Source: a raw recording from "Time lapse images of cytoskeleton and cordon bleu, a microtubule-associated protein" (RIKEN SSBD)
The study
The authors ask how microtubules affect condensate formation and actin assembly by the actin nucleator Cobl (cordon-bleu) at epithelial junctions, using cell recordings and assays with purified proteins.

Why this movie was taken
It is one of a cell-free TIRF set testing for filament severing, with buffer alone, 100, 200 or 400 nM Cobl, or 400 nM Cobl plus microtubules. This is 400 nM without microtubules. Grey shows rabbit skeletal muscle actin (20% Alexa Fluor 488-labelled), polymerized at 0.5 µM for 15 min and washed. At about the start, the solution was replaced with purified full-length mouse FLAG-Cobl, unlabelled and not visible, with no added actin monomer. Filaments are tethered by inactivated (NEM) myosin on the glass, in 0.5% methylcellulose at room temperature. Single field, 82 µm wide, 0.16 µm per pixel; 91 frames 10 s apart, 0 to 15 min. The paper describes 30 min of observation; whether this is an excerpt or was thinned in time is unknown. Lightly smoothed, fixed contrast, no bleach or drift correction; brightness is not comparable between movies.

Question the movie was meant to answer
What, if anything, happens to preformed actin filaments over time with 400 nM Cobl, judged against the buffer control?

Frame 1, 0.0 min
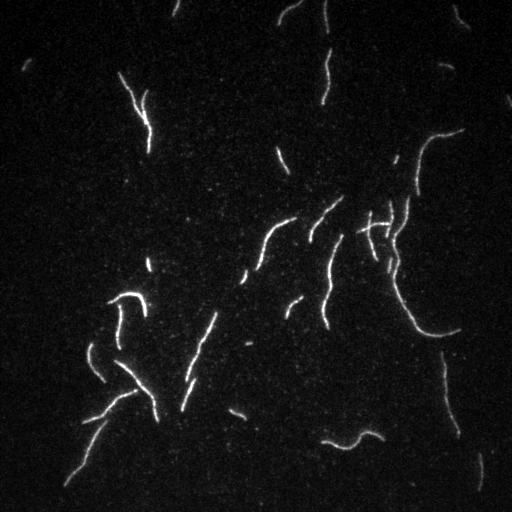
These are single actin filaments, polar polymers of ATP-hydrolysing subunits, held to the glass at scattered points by inactivated myosin that binds but cannot pull, while methylcellulose keeps the free stretches near the surface. The wash removed most free monomer and none was added back, so the filaments should lose subunits slowly from their ends, until enough is released to balance the loss. Cobl, unseen here, carries three actin-binding WH2 domains. In other work these nucleate filaments, and a WH2-containing fragment of human Cobl also severed them (PMC4559358); WH2 repeats can sequester monomers too. The test is which effect dominates: severing should open gaps inside a filament and leave pieces in line, whereas depolymerization should shorten filaments from their tips.

At the start roughly three dozen filaments are present, from about 1 µm fragments to one near 30 µm, and most are continuous along their length. Gentle bends probably reflect thermal bending fixed by the tethers. Forks and crossings are more likely overlaps than branches, since no branching factor was added. Some filaments already lie end to end across a small gap, as in the close-up. Those breaks could be early Cobl severing, or shear during the wash, so only gaps that open from now on can inform the severing question.

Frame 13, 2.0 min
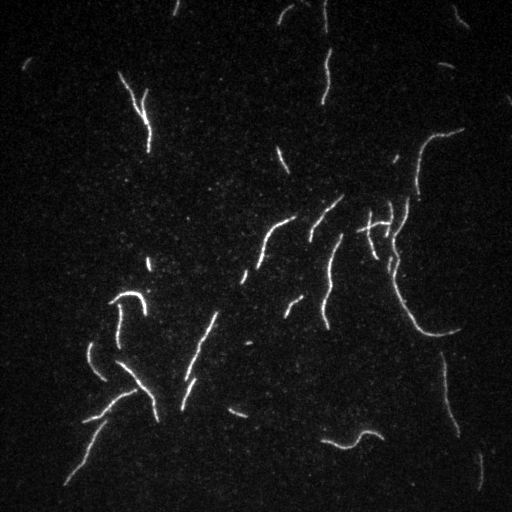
One filament is cut almost at once, but the rest are nearly unchanged after two minutes, so 400 nM Cobl is not causing rapid, widespread severing or disassembly. The cut is in the curved filament crossing the upper edge of the field: within the first half minute its outer stretch bends away from the line of the filament, separates, and the freed piece then pivots and fades at the margin while the remaining part stays put. That is how a filament behaves when it breaks between a tethered and a poorly held stretch. Coming so soon after the exchange of solution, it could be early Cobl severing or breakage under residual flow or thermal strain.

Nearly all other filaments remain continuous, keep their bends and hold both tips to within a few tenths of a micron. Gaps that were already present have not widened appreciably. Barbed ends washed free of monomer lost about 3.6 subunits per second in another assay (PMC10692737), which would remove over 1 µm in this time; the largest loss among the tips here, at the upper tip of the longest filament, is about 0.4 µm. Such steady tips suggest that residual monomer is close to balancing loss, or that Cobl or the myosin tethers slow it; only the buffer control could separate these. A slight general dimming is probably bleaching, since lengths are preserved.

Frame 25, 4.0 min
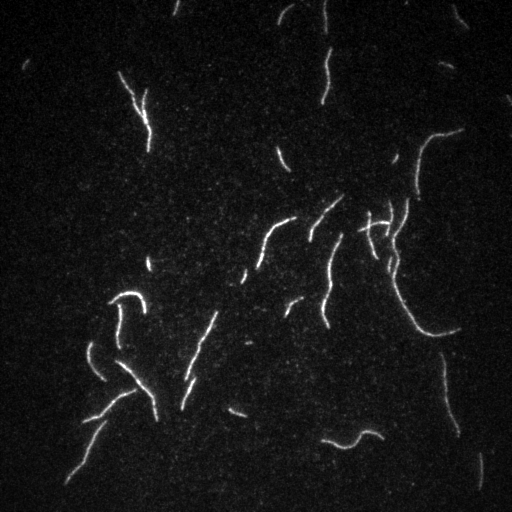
The filaments remain largely stable through four minutes of Cobl: nearly all keep their bends and tip positions, so continued exposure has not produced widespread severing. One new candidate break appears. At about 3.3 minutes the outer arm of the forked pair, until then smooth, develops a sharp kink with a dim notch in it, and the two sides become slightly offset. A filament that has lost contact between subunits at one point, and so relaxes its bend there, would look like this, but no dark gap has opened yet.

Subunit loss is small and confined to tips. The upper tip of the longest filament has retracted about 0.8 µm since the start, a little over one subunit per second, and the lower end of the hooked filament is shorter by several tenths of a micron. The short filament near the left margin loses a few tenths. Slow release from one end of a polar filament fits, although a poorly tethered tip lifting out of the thin TIRF layer could add to it. The pre-existing gaps between in-line pieces stay almost the same width, so the ends facing them are not shortening quickly. The isolated filament in the upper middle bends slightly more at its lower end, probably because that end is less tightly tethered.

Many filaments dim without shortening, which fits bleaching better than disassembly. The freed piece beyond the early cut at the upper edge is no longer clear, having probably diffused out of the imaged layer.

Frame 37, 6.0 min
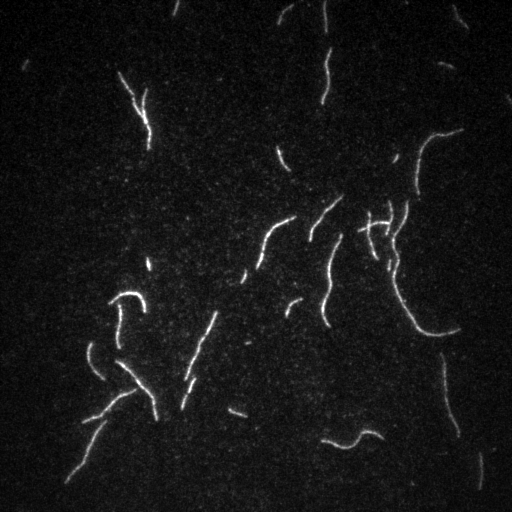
Severing now produces its first clear in-line gap, while most filaments still lose little actin. The lower piece of the close in-line pair thins at one point from about 5 minutes and is interrupted by 6 minutes, when a gap of about 0.3 µm separates two aligned halves. Bleaching explains this poorly: filaments in general have lost only one or two tenths of their brightness, whereas this site has lost most of its signal. The outer tips of both halves stay in place, so tethers probably hold them. The notch in the outer arm of the forked pair persists without opening much. The older gaps keep their width.

Slow end loss continues. The upper tip of the longest filament and the stem of the forked pair end roughly 0.3–0.5 µm short of their earlier positions, about one subunit per second, though fading tips would look similar. The short piece lying beside the longest filament also shortens from its upper end. Even fragments about 1 µm long persist; unopposed loss of several subunits per second would have erased them in these two minutes.

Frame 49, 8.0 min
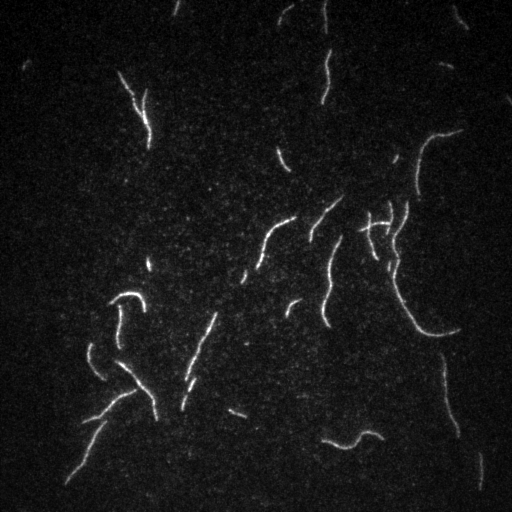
Rare severing continues alongside slow loss from the ends. The gap in the lower piece of the in-line pair has widened to about 0.6 µm and is clearly dark, with both halves still aligned. The short curved filament at the upper edge, already cut once near the start, breaks again: a gap of about 0.4 µm opens near its middle between roughly 6 and 7 minutes. The kinked outer arm of the forked pair is close to parting at its notch. Since continuous stretches have kept about four fifths or more of their brightness in most filaments, bleached label alone should not leave such dark intervals. Most of the other filaments remain unbroken, so severing is still infrequent.

End loss is visible too. The smallest isolated fragment, to the right of the close in-line pair, shrinks from a short rod to a spot near the resolution limit. The short piece beside the longest filament has lost about a third of its length since 4 minutes, and several longer filaments lose about 0.3 µm from one tip while the opposite tip stays put. That is roughly one subunit per second, as expected if one end of a polar filament sheds subunits faster than the other, though bleaching of a faint tip could contribute.

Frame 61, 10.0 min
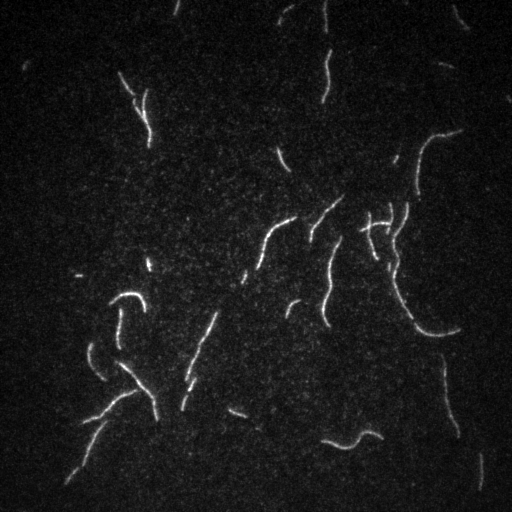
Filament severing speeds up, with at least four filaments parting in these two minutes. The longest filament opens a gap at about 8.7 minutes where it enters its lower curve; it reaches about 1 µm by 10 minutes and the facing ends are slightly offset, as if bending strain was released. The curved filament near the left margin breaks in its lower part at about 9 minutes, and the lowest filament breaks near its outer end at about 9.5 minutes, each now with a gap of about half a micron. The outer arm of the forked pair separates at its kink, and a second notch deepens closer to the fork.

The pieces stay nearly in line, probably held by myosin tethers. Several breaks lie at bends, where a strained filament would be easier to cut. Cobl's WH2 domains could weaken subunit contacts at rare sites, but light damage to labelled actin would also accumulate over time, so the buffer control is decisive.

End loss remains slow overall: the filament beneath the hooked one retracts about half a micron at its upper tip, and the smallest fragment disappears, by disassembly or detachment. A roughly 1 µm fragment appears suddenly near the left side at 8.7 minutes and persists, more like landing from solution than new nucleation.

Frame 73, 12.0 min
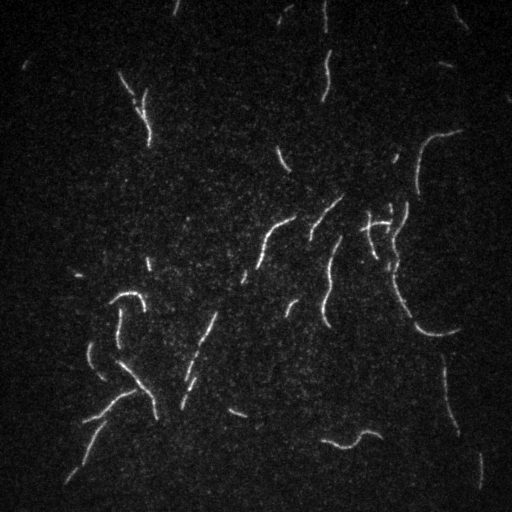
Severing is now at its most frequent so far, with new breaks outnumbering filaments that visibly shorten. The upper piece of the in-line pair is cut at two places at about 11 minutes, leaving dark gaps of about 0.9 and 0.6 µm between aligned segments. The short vertical filament beside the crossed group parts in its middle soon after 10 minutes. The longest filament develops a second, narrow gap in the straight part above its first one, and the long vertical filament near the right margin becomes interrupted at two sites at about 11.5 minutes. The second notch in the forked pair's outer arm opens. The S-shaped filament left of the crossed group shows a deepening notch.

Gaps opened earlier widen: that in the lowest filament grows from about 0.6 to 0.8 µm, and that in the curved filament near the left margin from about 0.5 to 0.7 µm. The fresh ends therefore lose subunits slowly, about half a subunit per second when shared between the two facing ends. Most pieces keep their positions and outer tips, probably because the tethers hold them, so a cut is seen mainly as a gap rather than rapid disassembly. Continuous stretches still keep more than half of their original brightness in nearly all filaments, so bleaching does not account for the dark intervals.

The rise in breaks fits rare Cobl-driven cuts accumulating, but cumulative light damage would do the same; this movie alone cannot separate them.

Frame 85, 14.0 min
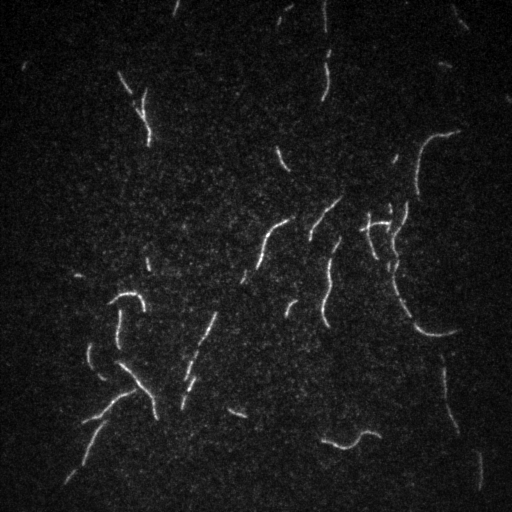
Severing continues, with further filaments breaking while most outer tips barely move. The filament just below the upper edge thins near its upper end from about 12.5 minutes and parts, leaving a piece about 1 µm long across a gap of roughly 0.6 µm. The S-shaped filament left of the crossed group turns its notch about a quarter of the way down into a gap of about 0.8 µm. The curved filament at the centre loses contact with a short stretch at its upper end, and the longest filament gains a third break between its earlier two. A notch also deepens in the bend of the hooked filament, and the short bright fragment above it suddenly loses signal in its middle at about 12 minutes. The pieces remain in line, so tip shortening cannot explain the gaps.

The gap in the curved filament near the left margin stays open, about 0.9 µm wide. The longest filament's first gap barely changes at about 1.2 µm, so its ends there are losing subunits slowly at most. In the upper piece of the in-line pair the larger gap reaches about 1 µm and is as dark as the background, which makes breakage much more likely than bleached label.

Breaks at scattered sites, at different times, suggest rare independent events. Cobl binding along filaments could cause them, but so could cumulative light damage.

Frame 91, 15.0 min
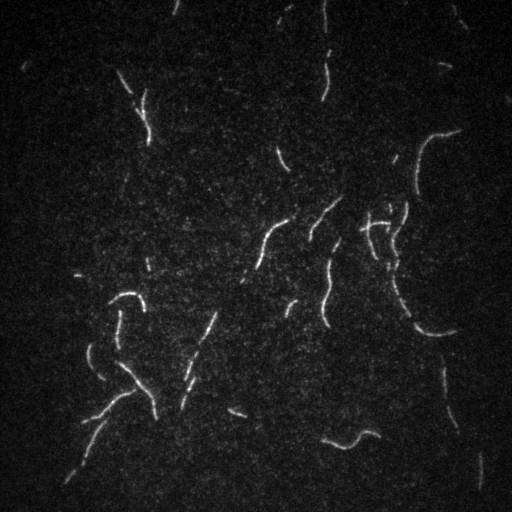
No further filament clearly parts in this last minute; instead the fresh breaks widen. The gap in the filament below the upper edge grows from about 0.6 to 1.0 µm and that in the S-shaped filament from about 0.8 to 1.1 µm, so newly exposed ends together lose about two subunits per second, faster than the ends around older gaps, which hardly move. In the upper piece of the in-line pair the aligned segments are separated by dark gaps of about 1.2 and 0.7 µm. The long vertical filament near the right margin is broken about halfway down, with a gap now above 1 µm, and the gap in the curved filament near the left margin persists at about 1 µm. The notch in the bend of the hooked filament deepens further and is probably a new break.

The small piece in line below the central curved filament breaks down to two faint spots, compatible with severing, subunit loss or bleaching. Most other tips hold position.

Over 15 minutes, then, the filaments mainly acquire scattered, late gaps while most of their length survives. That fits slow, infrequent severing by Cobl, with tethers holding the pieces, but the buffer control must show how much comes from light damage or spontaneous breakage.

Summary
Single actin filaments, held to the glass by inactive myosin, were left with Cobl and little free monomer. Their length therefore depended on subunit exchange at the ends and on any internal breakage. One filament at the upper edge was cut within the first half minute and its freed end swung away. Otherwise the filaments were nearly static to 4 min, apart from slow tip loss and a kink in the forked pair's outer arm. The first clear in-line gap opened between 5 and 6 min in the lower piece of the close pair, and another at the upper edge by about 7 min. Breaks became frequent between 8 and 12 min: the longest, lowest and curved left filaments parted at about 9 min, then the upper piece of the in-line pair, the short vertical filament and the long one near the right margin at about 11 min. The S-shaped filament and the one below the upper edge had followed by 14 min. End loss stayed slow: the stem of the forked pair lost about 1.1 µm in 15 min, roughly half a subunit per second. The pieces stayed in line, probably because tethers held them. By 15 min most of the original length remained, in roughly half as many pieces again.

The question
With 400 nM Cobl, preformed filaments acquire scattered internal gaps, mostly after 8 min, and lose little from their ends. About eighteen breaks can be recognised in some 220 µm of followed filament: three before 8 min, about twelve from 8 to 12 min, and three later. Tip shortening cannot produce gaps between pieces that keep their place, and filaments that kept about two thirds to three quarters of their brightness should not show fully dark gaps from bleaching. This supports slow, infrequent severing and argues against rapid disassembly. In the companion buffer movie, long filaments that could be followed stayed continuous for 15 min, although they were looser and moved more, so the comparison is imperfect. Gaps were few and doubtful at 100 nM Cobl and clear in several filaments at 200 nM. With 400 nM Cobl plus microtubules, well-held filaments that dimmed to a similar extent showed almost none. Light damage or spontaneous breakage alone is therefore unlikely, and Cobl is the probable cause, but each condition is a single field and Cobl itself is not seen.

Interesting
1. Breaks appear after a delay. Severing might need slow Cobl accumulation or several bound molecules; light might also weaken the filaments and add to a Cobl effect. Confidence in the delay is fairly good, in its cause low. Counting breaks per micron across Cobl doses and light exposures would separate these.

2. Gaps widen soon after a break and then almost stop: the longest filament's first gap reached about 1.1 µm within roughly a minute and a half of opening and was only about 1.3 µm at 15 min. The new ends may be stabilized by Cobl, residual monomer or tethers. I am fairly confident of the slowing, not of the cause. Labelled Cobl, and washing with monomer-free buffer after a cut, would test this.

3. Background fluorescence near the surface rises steadily, including well away from filaments, while filaments dim, and a short fragment arrives at 8.7 min. Released subunits or small actin–Cobl assemblies may be settling on the glass. However, the rise begins before most breaks and also occurs at 100 nM Cobl, where few filaments break, so it is not a measure of severing. Confidence in the cause is low. Two-colour imaging of Cobl and actin, with an actin-free field as control, would test it.

